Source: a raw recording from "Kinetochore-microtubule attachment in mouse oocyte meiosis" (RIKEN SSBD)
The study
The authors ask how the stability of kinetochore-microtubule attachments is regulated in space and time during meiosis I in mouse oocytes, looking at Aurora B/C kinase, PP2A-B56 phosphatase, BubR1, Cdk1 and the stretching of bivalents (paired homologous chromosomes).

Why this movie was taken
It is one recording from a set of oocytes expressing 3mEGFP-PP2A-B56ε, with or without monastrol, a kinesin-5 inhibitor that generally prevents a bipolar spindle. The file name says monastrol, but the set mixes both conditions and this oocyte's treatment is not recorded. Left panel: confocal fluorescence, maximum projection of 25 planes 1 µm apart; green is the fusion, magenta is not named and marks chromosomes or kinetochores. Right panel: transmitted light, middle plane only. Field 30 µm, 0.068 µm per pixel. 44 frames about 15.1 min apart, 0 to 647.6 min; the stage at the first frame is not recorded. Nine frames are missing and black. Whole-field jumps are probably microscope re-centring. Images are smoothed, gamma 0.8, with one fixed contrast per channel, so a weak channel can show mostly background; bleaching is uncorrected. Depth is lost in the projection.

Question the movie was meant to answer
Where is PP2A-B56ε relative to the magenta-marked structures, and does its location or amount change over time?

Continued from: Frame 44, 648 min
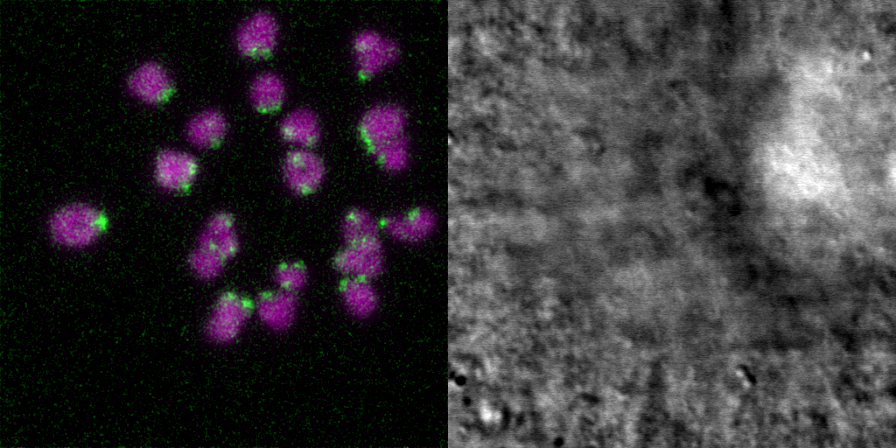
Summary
Kinetochores hold microtubules through opposing activities: Aurora B/C phosphorylation releases attachments, and PP2A-B56, partly recruited by BubR1, stabilises them. This oocyte begins in prophase I, with chromatin around its nucleolus and PP2A-B56ε apparently kept out of the nucleus. Between 60 and 90 min the nucleolus disappears, compact bivalents form and the phosphatase fills the former nuclear space, marking nuclear breakdown, probably driven by Cdk1. The bivalents spread by 120 min, then shuffle without congressing.

One PP2A-B56ε speck is traceable at a left-hand bivalent from 120 min. Foci emerge on several bivalents between 211 and 241 min, mark most by 286 min, and keep gaining until about 530 min, ever more slowly. They level off, then are dimmer at 648 min. They mostly face the group's centre, giving a rosette without a plate or shared stretch. Single bivalents move outward after about 467 min, and the rosette expands by 648 min. Homologues have not visibly separated about 9.5 h after breakdown, and bivalents stay about 3 µm long. A monopolar spindle, as monastrol would cause, best explains this, but the spindle is unlabelled, an unpolarised microtubule ball could look similar, and the treatment is unrecorded.

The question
The movie answers this partly. PP2A-B56ε location clearly changes: it is diffuse and largely excluded from the nucleus at 0 min, enriched around the bivalents but without general foci at 90 to 151 min, at the inward-facing ends of most at 286 min, and brightest there at about 530 min. The foci persist at 648 min. Local enrichment therefore rises for over 7 h after nuclear breakdown, despite uncorrected bleaching, without visible alignment or bivalent stretching.

Two other oocytes of the set, treatment also unrecorded, did stretch their bivalents, to over 4 µm. In one, foci were bright early, before stretching, and dimmed as it proceeded; in the other, foci kept gaining while bivalents stretched. Stretching is therefore not required for recruitment, but low tension and time-dependent accumulation, as proposed for mouse oocytes (PMC7072534), cannot be told apart here. Kinetochore and pericentromere cannot be separated without another marker. The brightest foci saturate the display, so late gain may be underestimated; the late dimming could be bleaching or depth, and missing frames blur exact timing.

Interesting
1. One bivalent moves outward from 467 to 572 min with its PP2A-B56ε-marked end trailing. Microtubules or chromokinesins may push its arms; depth movement could contribute. I am moderately sure. Image microtubules in 3D, then deplete the chromokinesin Kid.

2. Bivalents carry unequal foci: the outlier's is among the brightest, while several remain faint at 648 min. The bright one may be the first to appear, as a speck was already there at 120 min. Recruitment may depend on each kinetochore's attachment or centromere size, though overlap and viewing angle also matter. I am moderately sure of the difference, unsure of its cause. Quantify foci in 3D against a constitutive kinetochore marker, BubR1 and cold-stable microtubules.

3. The diffuse PP2A-B56ε signal falls between 151 and 648 min, while the foci brighten for most of that time. Diffuse signal also falls in the three other oocytes, whether their foci strengthen or fade, so movement onto kinetochores is not its main cause. Bleaching probably explains much of it, but turnover of the fusion could contribute. I am moderately sure. Bleaching-corrected imaging would measure total loss, and photobleaching recovery at foci would measure exchange.

